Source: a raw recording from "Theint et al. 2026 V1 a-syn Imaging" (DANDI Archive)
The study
Lewy body dementias involve alpha-synuclein aggregates in cortical neurons and impaired visual perception. Thy1-jRGECO1a mice were injected in primary visual cortex (V1) with alpha-synuclein pre-formed fibrils, which seed aggregates, or a control solution, then imaged awake through a cranial window over following months.

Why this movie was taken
One of many recordings collected to compare spontaneous and visually evoked activity; not chosen for its content. Mouse 649, awake, head-fixed, black screen, no visual stimulus, 4 months after injection; fibril or control is not stated. Upper layers of V1, single plane. jRGECO1a brightens when neurons and their processes fire; it does not report aggregates. Left: fluorescence, fixed contrast. Right: dF/F of the same field against each pixel's 30th percentile, smoothed, 0% black to +60% white, dim pixels damped; faint flickering grain is photon noise. Excerpt of 59.6 s (raw frames 1643-2242 of 3000, 10 Hz), 4 averaged per frame, so 0.4 s per frame; brief events are blurred. 1.1 µm per pixel, each panel about 410 µm wide. Rigidly aligned in-plane; depth motion remains and bleaching is uncorrected. May be rotated or mirrored.

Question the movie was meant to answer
What spontaneous activity, if any, occurs in this field without visual stimulation, and where and when?

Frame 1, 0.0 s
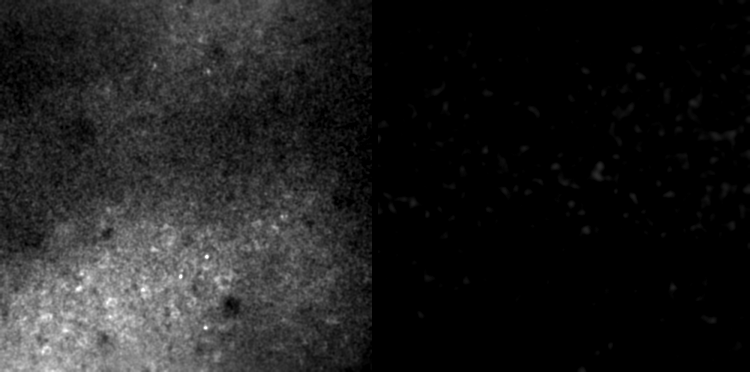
The upper layers of V1 are quiet at this moment: dF/F is close to zero almost everywhere, and its faint specks gather where fluorescence is dim, as expected of photon noise rather than firing. The tissue is a dense felt of dendrites and axons with scattered cell bodies, most of the Thy1-driven indicator normally being in excitatory pyramidal neurons. When such a neuron spikes, calcium enters through voltage-gated channels, binds jRGECO1a and brightens it within tens of milliseconds; the signal then fades over some hundreds of milliseconds as calcium is pumped out.

Resting fluorescence comes mainly from a diffuse neuropil haze, strongest in one corner, with small bright points that may be processes or indicator-filled debris. The round dark gaps are probably vessels cut across or unlabelled cell bodies, and the broad dim band could be shadow from surface vessels or uneven depth.

With no visual stimulus, any activity must come from ongoing cortical and thalamic drive, which in awake mice varies with arousal and movement. The recording asks whether that drive recruits single cells, local neuropil or the whole network. Fibril-seeded aggregates could alter this balance, but this animal's treatment is not stated and the indicator cannot show aggregates.

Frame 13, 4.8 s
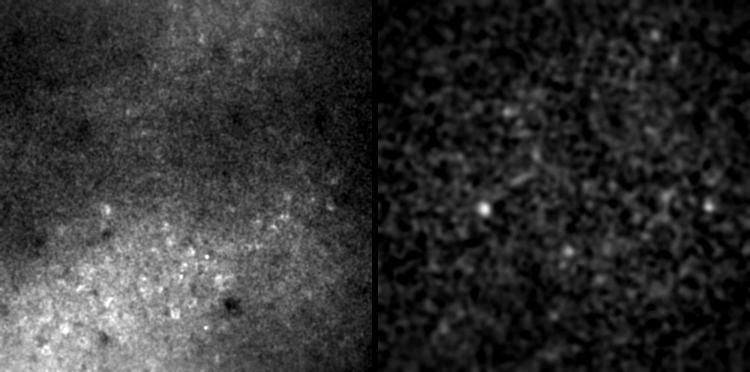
Single neurons are now firing one after another, without the whole network joining in. At 0.8 s a cell body beside the large dark gap brightens as a small ring, as expected when the indicator fills the cytoplasm but not the nucleus, and it is lost by 1.2 s. Two somata about 105 µm apart in the bright corner follow: one stands out at 1.6 s, while the other builds to a peak at 2.0 s and is gone by 2.8 s. At that moment a cell bordering the gap and another about 110 µm beyond it flare. Such brief transients probably reflect short spike bursts, driven by whatever inputs each cell happens to receive.

After a quieter spell, several scattered spots rise together at 4.8 s, the strongest at the edge of the bright region, with a thin streak nearby that may be a dendrite. Fluorescence also lifts by a few percent across the field, as shared neuropil drive would do. The fine texture of the tissue changes too, so a small depth shift may have altered which cells are seen.

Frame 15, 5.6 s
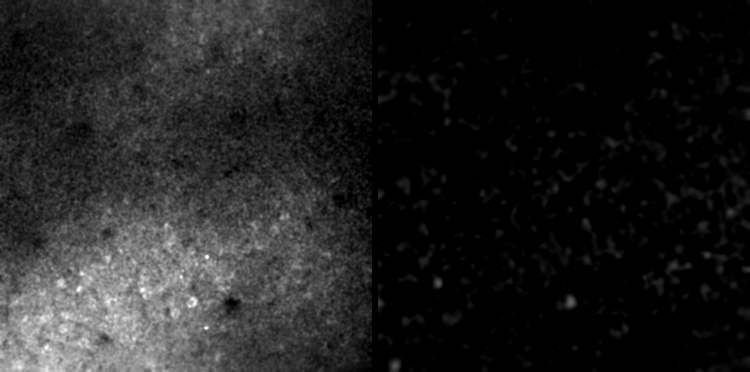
The shared brightening at 4.8 s collapses within 0.8 s, probably because firing and neuropil drive subside while the brain also moves slightly in depth. The brightest soma at the edge of the bright region and the dendrite-like streak are gone by 5.2 s, and by 5.6 s the whole field has lost about 9% of its fluorescence. jRGECO1a falls fast enough for this, its half-decay in V1 of these mouse lines being 0.11 to 0.18 s [PMC6181368]. Some of the small bright points that should not follow calcium also dim at 5.6 s, and several cell bodies fade from view, so a change of focus probably adds to the loss. A shared neuropil drive at 4.8 s therefore remains possible.

Against this drop, one ring-shaped soma beside the large dark gap stands out at 5.6 s, at the site that brightened at 0.8 s. It may be firing alone, or the shift may have centred it in the plane; its ring was already visible at 5.2 s with a smaller rise.

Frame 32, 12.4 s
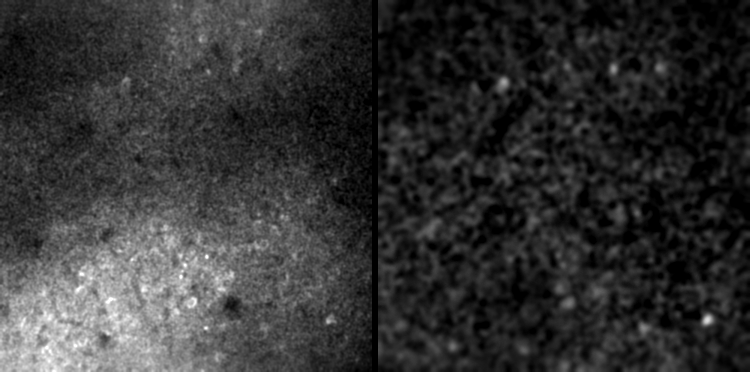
Individual neurons keep firing in turn, and one can now be identified as active with more confidence. A soma about 100 µm from the large dark gap flares alone at 6.4 s. The ring-shaped soma beside the gap, raised at 5.6 and 6.8 s, then brightens from 7.6 s to a peak at 8.4 s, when its ring is filled and it stands about 45% above the tissue around it. It is weaker at 8.8 and 9.2 s and back to baseline by 9.6 s. Surrounding tissue does not rise with it, so focus alone is an unlikely cause. Because the indicator's half-decay is only 0.11 to 0.18 s [PMC6181368], such a long signal means that spiking continued and then tapered.

Two upper sites also flare at 8.4 s. As the ring fades, another soma deep in the bright region stays bright at 8.8 and 9.2 s beside a weaker pair, and a different cell follows at 10.0 s. By 12.4 s one strong soma far beyond the gap and a few weaker spots are active. This turnover suggests sparse, shifting recruitment.

Fluorescence also changes across the whole field, dropping by about 8% at 11.6 s. The small bright points do not dim with it, which favours a shared fall in neuropil calcium over depth motion.

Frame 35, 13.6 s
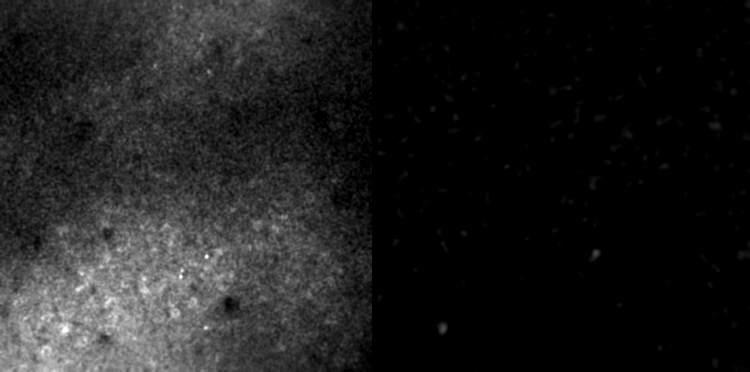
One neuron deep in the bright region now fires a strong burst, and it does so largely alone. Its soma is unremarkable at 12.4 s, flares into a solid bright disc at 12.8 s and stays nearly as bright at 13.2 s. Because the surrounding tissue does not brighten to match, sustained spiking is more likely than a focus change. A soma about 55 µm away rises weakly beside it at 12.8 and 13.2 s, which could be shared input, but it is too weak to prove recruitment. Meanwhile, the soma beyond the dark gap fades by 12.8 s and is gone by 13.2 s.

At 13.6 s fluorescence falls by about 9% across the field, and the burster looks only weakly raised in dF/F. Compared with the tissue around it, however, it is still about 20% brighter, much as at 13.2 s, so most of its apparent drop belongs to the field and the cell probably still holds calcium. The small bright points near the gap keep their brightness, so defocus or dimmer illumination is an unlikely cause. The neuropil has more probably lost calcium together, as if network drive briefly fell.

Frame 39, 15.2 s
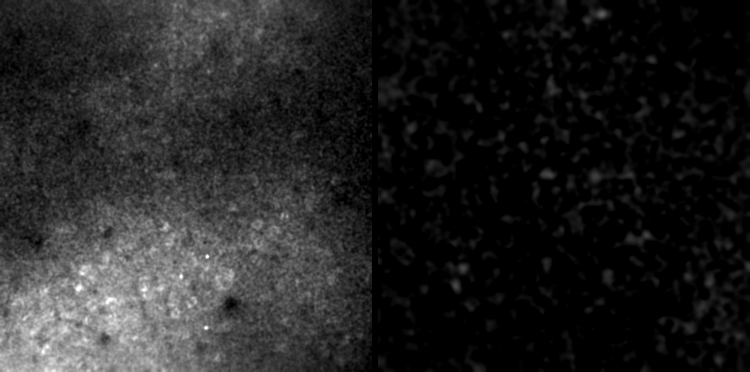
Several separated neurons or processes brighten within the same second as the neuropil rises, so loosely shared recruitment is plausible. At 14.0 s a compact spot bordering the large dark gap and another in the dim upper tissue flare. A second upper spot, faint at first, peaks at 14.4 s, when the first gains a short tail that could be a proximal dendrite. All three are weak by 14.8 s and almost gone at 15.2 s.

The staggered peaks fit separate brief spike bursts better than one common jump in focus. Fluorescence lifts by about 4% above its usual level across the field at 14.4 s and is below it at 15.2 s, which may be the neuropil following the same passing drive. Small focus changes could still alter which cells are seen. By 15.2 s ring-shaped somata are visible again beside the gap with little dF/F, so they are in focus but not clearly firing; the compact spot belongs to a different cell, about 50 µm from the ring that was active earlier.

The burster deep in the bright region is near baseline by 14.0 s.

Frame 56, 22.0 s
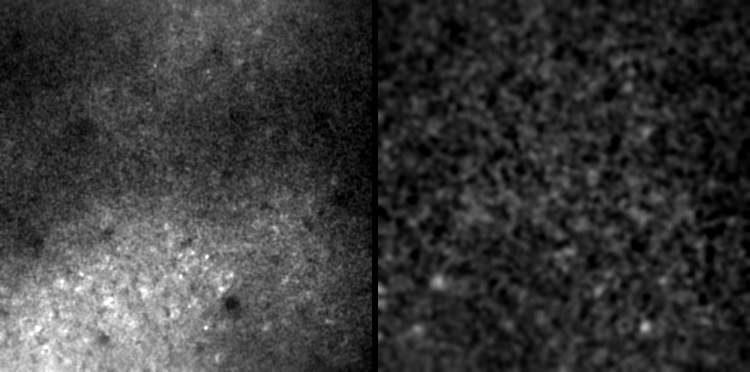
Two neurons bordering the large dark gap fire together once, and the nearer one then bursts again and again on its own. It is raised at 16.0 s, and at 16.4 s both somata, about 20 µm apart, are bright, filled discs while nearby tissue barely changes. The farther one sits where the compact spot flared at 14.0 s, so it is probably the same cell firing again. The nearer cell bursts without it at 17.2 s, at 18.8 to 19.2 s and at 21.2 to 21.6 s, so the one coincidence says little about shared input. Between bursts its signal disappears within a frame or two, as expected of an indicator with a half-decay of 0.11 to 0.18 s [PMC6181368].

Fluorescence drops across the whole field at 16.8 and 17.6 to 18.4 s, by about 13% at 18.0 s, with hardly any cell visibly active. The small bright points do not dim, so a shared loss of neuropil calcium is more likely than depth motion. The neuropil then recovers, one soma deep in the bright region fires at 20.8 s, and others there and beyond the gap follow at 22.0 s, when the field stands about 6% above its usual level.

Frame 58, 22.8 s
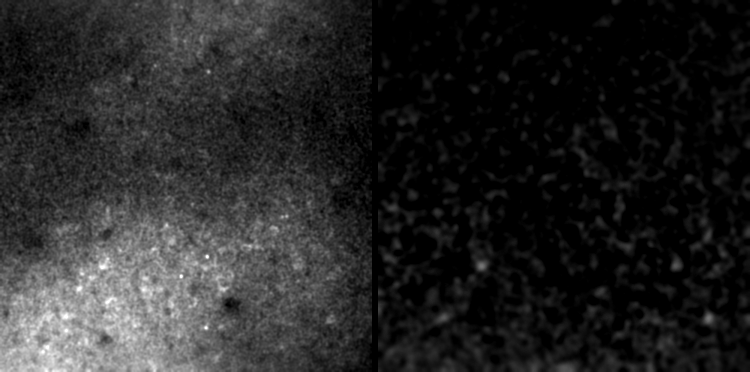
A fresh set of scattered neurons takes over from those active at 22.0 s while the neuropil is still high, and both then subside. At 22.4 s the two clearest earlier spots are gone. A soma farther beyond the dark gap, roughly 70 µm from the one seen there before, flares strongly; it lies where the strong soma fired at 12.4 s, so this is probably a cell returning. A compact spot with a fainter companion flares at the upper edge of the bright region, and a few weaker spots rise in the dim upper tissue. Their separation suggests independent spike bursts under loosely shared drive, though changing focus may have revealed some of them.

At 22.8 s fluorescence falls through the upper field, to about 5% below its usual level, but much less in the bright region, whose deepest part stays slightly raised. Neuropil drive may therefore be ending unevenly; a slight tilt of the tissue could do the same. The soma beyond the gap remains weakly visible in both signals, consistent with residual calcium. One new spot in the bright region could be firing or newly in focus.

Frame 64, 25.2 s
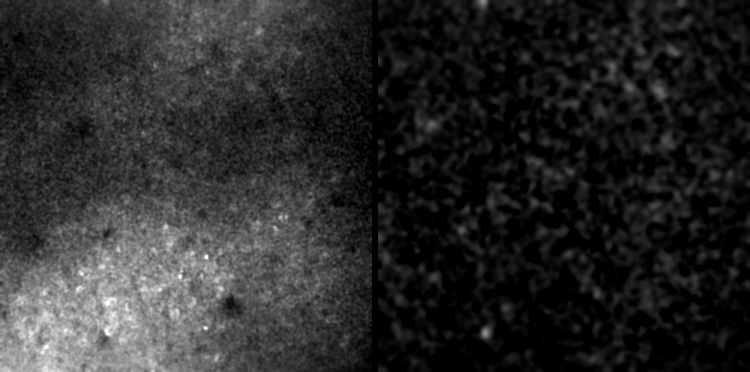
Sparse firing continues through weak, short-lived events, then the neuropil and several separated neurons brighten together at 24.8 s. Before that, a soma at the far margin of the bright region stands out at 23.2 s and has faded by 23.6 s, when weaker spots appear elsewhere. At 24.4 s fluorescence is about 9% below its usual level almost everywhere and no soma stands out, while the small bright points keep their brightness. A brief, shared loss of neuropil calcium explains this better than depth motion.

The rebound at 24.8 s is abrupt, about 16% in 0.4 s, and three sites clearly exceed it: one in the dim upper tissue, an elongated spot at the site of the earlier repeated burster bordering the large dark gap, and a soma beside a smaller gap deep in the bright region. This looks like a moment of common drive that lifts the neuropil and brings a few cells to fire, although some movement may add to so fast a change. By 25.2 s only the last soma remains distinct, dimmer in dF/F and still visible in fluorescence, as expected of declining firing and clearing calcium.

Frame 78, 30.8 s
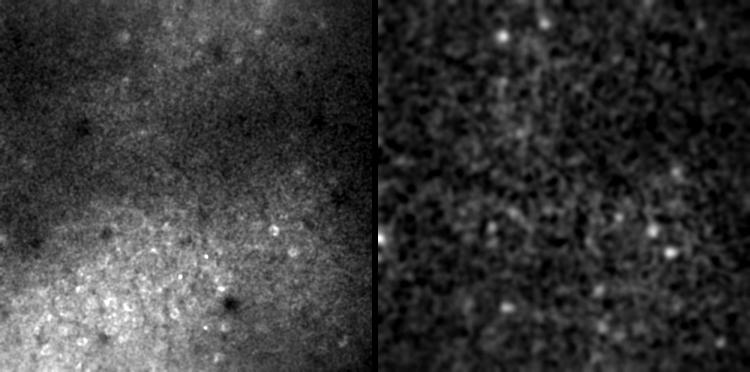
Single neurons keep firing in turn, and from 30.0 s more cells become active as the neuropil rises. At 26.0 s the repeated burster bordering the large dark gap brightens with a thin extension, perhaps a proximal dendrite, and it is raised again at 27.2 and 30.4 s and weakly at 30.8 s, so it is probably one cell firing repeatedly. At 27.6 s two somata roughly 140 µm apart, one deep in the bright corner and one at its upper edge, flare in the same frame. At 28.0 s the neuropil is raised in the lower field and depressed in the upper field, so shared drive may be regional, although tilt could contribute.

At 30.0 s a soma deep in the bright region fires a strong, isolated burst, filling its disc. At 30.4 s two upper cells about 50 µm apart, a soma just beyond the gap and another about 90 µm from it are all strongly raised.

At 30.8 s the last of these is joined by a neighbour about 30 µm away, so their signals overlap without starting together. One upper cell and a margin spot stay bright from 30.0 to 30.8 s, supporting sustained firing. Field fluorescence is then about 6% above its usual level, which fits wider network drive more than refocusing.

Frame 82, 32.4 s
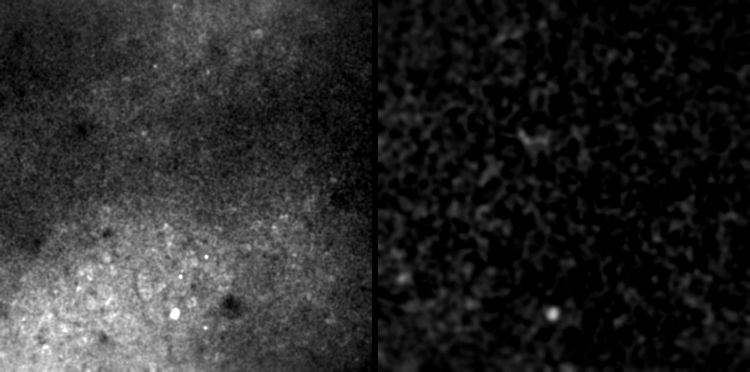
One neuron in the bright region, about 60 µm from the large dark gap, builds up calcium while most cells around it fall silent. Its soma is a modest ring at 30.8 s, brightens at 31.6 s and becomes a solid bright disc by 32.4 s, about 34% above the tissue around it. This stepwise rise over about a second suggests sustained or repeated spiking that adds calcium faster than the cell clears it. At the same time field fluorescence sinks from about 5% above its usual level to just below it, so the wider network drive is probably ending; refocusing cannot readily raise one cell during that decline, but may sharpen its outline.

Before that, two separated sites, one in the dim middle tissue and one at the upper edge of the bright region, peak at 31.6 s. The second is weak by 32.0 s and the first lingers into that frame, consistent with brief bursts.

The pair beyond the gap diverges: one cell loses its dF/F by 31.2 s, with a ring still visible there at 31.6 s, while the other peaks at 31.6 s and is still clearly raised at 32.0 s.

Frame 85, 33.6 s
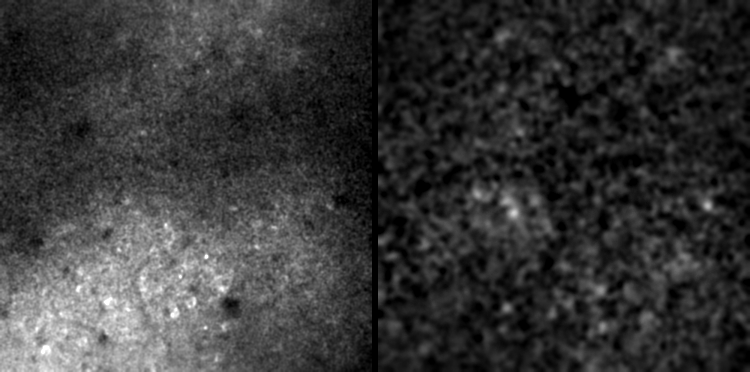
The neuron in the bright region keeps its calcium raised for most of another second and then lets it go. Its soma is a filled disc at 32.4 s, stays clearly raised but weaker at 32.8 and 33.2 s, and is near baseline by 33.6 s. Since jRGECO1a in V1 of these lines loses half its signal in 0.11 to 0.18 s [PMC6181368], clearance alone would have finished within a frame or two, so the cell probably went on spiking at a falling rate until about 33.2 s. It remains in focus as a ring while fluorescence around it rises, so defocus cannot explain the fade. The ring-shaped neighbour about 20 µm away rises weakly at 32.8 s only, too briefly to show that it was recruited.

Activity then shifts to the upper edge of the bright region. A diffuse patch some 80 µm wide is faint at 33.2 s and brighter at 33.6 s, with two or three compact spots within it. Local neuropil and a few cells may be sharing input there, on top of a field-wide rise of about 4% that probably reflects broader drive. An isolated spot near the far margin is more likely a single cell or process firing.

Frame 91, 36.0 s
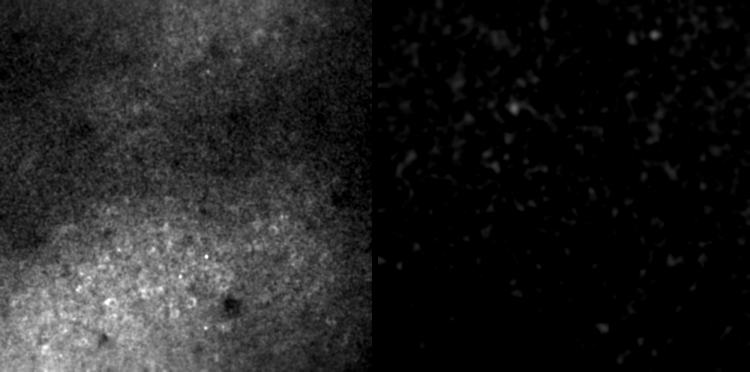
Sparse firing continues, led by a neuron about 25 µm from the large dark gap. Its soma rises modestly at 34.8 s, becomes a filled bright disc about 70% above the tissue around it at 35.2 s, is weaker by 35.6 s and remains faintly raised at 36.0 s, even as fluorescence falls about 7% below its usual level across the field. This sequence at one fixed site fits a strong spike burst followed by tapering firing and calcium clearance. The small bright points do not dim at 36.0 s, so the general drop is more probably a shared loss of neuropil calcium than depth motion. Another soma on the near side of the gap had already flared at 34.0 s and faded by 34.4 s, so the two cells fired in turn.

At 35.2 s a soma beyond the gap, one deep in the bright region and a site in the dim upper tissue brighten too. The soma beyond the gap is lost by 35.6 s; the upper site becomes elongated, perhaps as a dendrite lights up, and lingers weakly at 36.0 s. The field is raised at the same time, which makes shared drive plausible.

The patch at 33.6 s largely vanishes by 34.0 s, as brief local neuropil input would.

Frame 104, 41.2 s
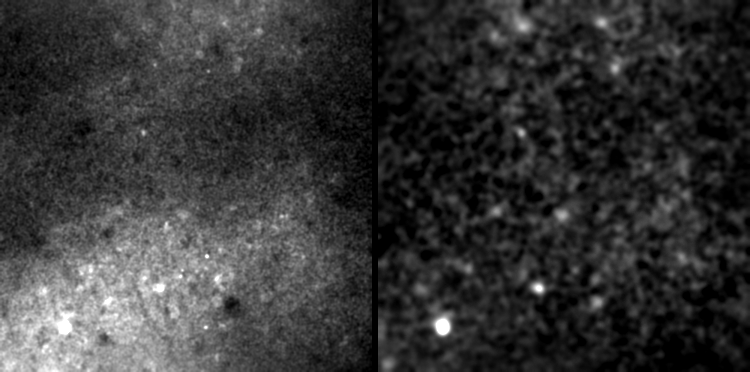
Spontaneous firing stays sparse at first, then a pair of neurons deep in the bright region bursts together. At 40.8 s two somata about 55 µm apart become bright discs from an unremarkable start at 40.4 s. They are the cell that burst at 12.8 s and the neighbour that rose weakly with it then, so shared input or a connection between them is now more plausible. By 41.2 s the neighbour is lost while the stronger cell saturates dF/F, joined by a soma about 115 µm away. Focus alone is unlikely to produce so large and local a rise.

Earlier, single cells take turns. One bordering the large dark gap is active at 36.8 s, and at 37.2 s a soma about 110 µm beyond the gap nearly doubles its fluorescence relative to its surroundings, while a cell in the upper tissue also bursts; the first is still raised at 37.6 s. A cell about 30 µm from the later burster follows at 38.4 s.

At 39.6 s fluorescence is about 6% below its usual level across the field, then one soma beyond the gap bursts at 40.0 s and many scattered spots follow at 40.4 s. At 41.2 s the field is about 5% above its usual level. The neuropil and the number of active cells thus rise together, as loosely shared drive would produce.

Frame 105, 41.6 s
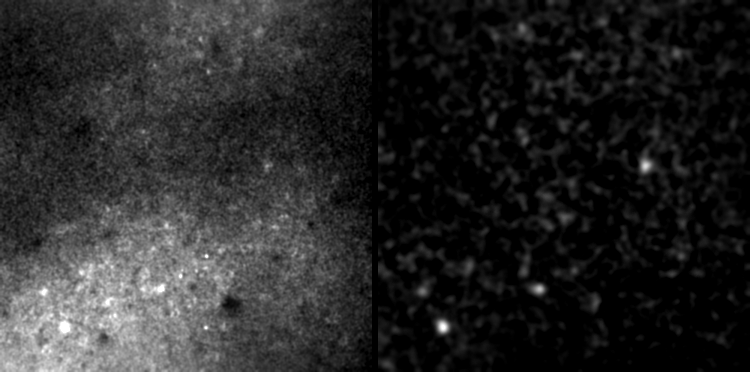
The strong burster deep in the bright region is probably still spiking, though less, as its soma stays a bright disc in fluorescence while its dF/F core is smaller and no longer saturated across its width. The indicator loses half its signal in 0.11 to 0.18 s [PMC6181368], so 0.4 s of clearance alone should have taken most of it. The second soma, about 115 µm away, looks dimmer in dF/F, but against the tissue around it it keeps almost all of its rise, about 30%. Fluorescence falls by about 7% across the field in this step, so much of the parallel dimming belongs to the neuropil and says nothing about shared input between the two cells.

Against this drop, a new soma or process lights up in the dim middle tissue, roughly 285 µm from the burster, and appears in fluorescence where little stood out before. A fresh local burst is likely, though a small shift may have brought it into focus. Most of the weaker spots at 41.2 s are lost, which fits brief events that end as network drive subsides.

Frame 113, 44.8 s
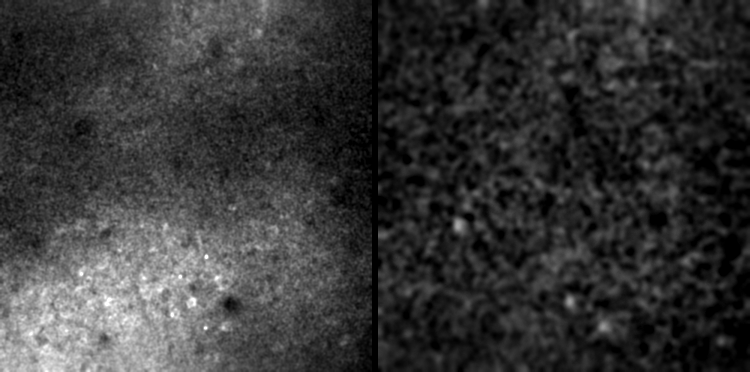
The previous burster falls silent, and the ring-shaped soma beside the large dark gap takes over with a strong burst. The deep burster is raised at 42.0 s and near baseline by 42.4 s, while the soma that joined it stays bright until 42.4 s, arguing for separate declines. The spot in the dim middle tissue is gone by 42.0 s.

The ring-shaped soma rises at 42.0 s, fills its ring and saturates dF/F at 42.4 s, is weaker at 42.8 s and is back to baseline at 43.2 s. It stands up to 45% above tissue that hardly changes, so this is firing rather than refocusing. A smaller site about 45 µm away, on another side of the gap, rises with it at 42.4 and 42.8 s. A different soma deep in the bright region briefly stands out at 43.6 s, a spot at the margin of that region flares at 44.0 s, and a far-margin site rises at 43.2 s and again at 44.4 s.

At 44.8 s the ring and the smaller site return together, more weakly, as the whole field lifts by about 5%. Their second joint rise makes shared input possible, but the field-wide lift and sharper rings leave this event less certain than the burst at 42.4 s.

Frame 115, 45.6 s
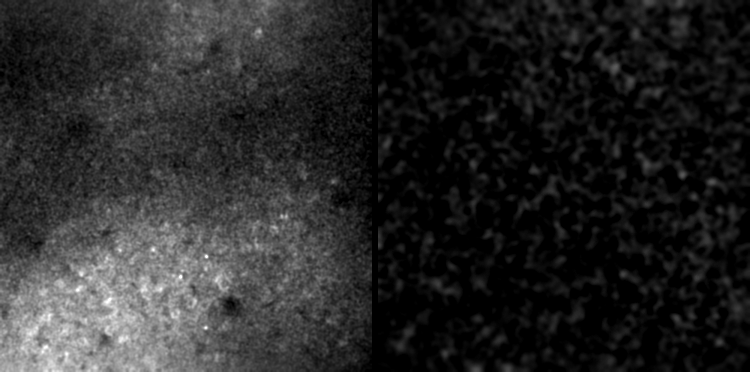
Brief firing passes to other separated neurons, and within 0.4 s most of it has ended. By 45.2 s the ring-shaped soma and the smaller site beside the large dark gap have nearly lost their dF/F although the ring can still be seen in fluorescence, so falling calcium explains this better than defocus. A soma or process at the margin of the bright region, also raised at 44.8 s, persists but weakens, as expected of a decaying transient.

Meanwhile a compact site in the dim upper tissue flares, together with two weaker spots deep in the bright region. With the farthest about 370 µm apart, independent bursts are plausible, although some common drive cannot be excluded while the neuropil is still slightly raised.

At 45.6 s the field returns to its usual level, slightly lower in the bright region than above it, and the upper site remains only weakly visible. This is an ordinary return to baseline, not a deep field-wide drop, and no broad silencing or large depth shift is needed to explain it. Weak firing could still go undetected.

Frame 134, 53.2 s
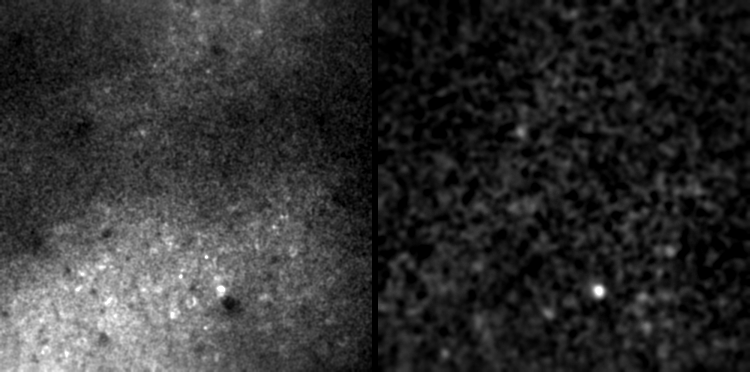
Firing stays sparse but several known cells return, ending with a strong, largely solitary burst from the neuron bordering the large dark gap. After a burst deep in the bright region at 46.4 s, a dim upper site and two sites about 50 µm apart near the upper edge of that region are active at 46.8 s, and the ring-shaped soma is raised at 47.6 and 48.0 s.

At 49.2 s the pair of deep somata about 55 µm apart, which burst together at 40.8 s, become bright discs again in the same frame. This repetition makes shared input or a connection more likely than chance overlap. A third cell nearby and another far beyond the gap join at 49.6 s and are still raised at 50.0 s as the pair fades.

The ring-shaped soma fires strongly at 50.4 s, with other scattered spots, and is weaker at 50.8 s. At 52.0 s fluorescence is about 6% below its usual level across the field without any dimming of the small bright points, so neuropil drive has probably fallen.

The gap-bordering cell then rises at 52.8 s and saturates dF/F at 53.2 s; it is the cell that burst repeatedly from 16.4 to 21.6 s. The ring-shaped soma is sharply in focus at that moment with little dF/F, so being in focus does not by itself produce a rise.

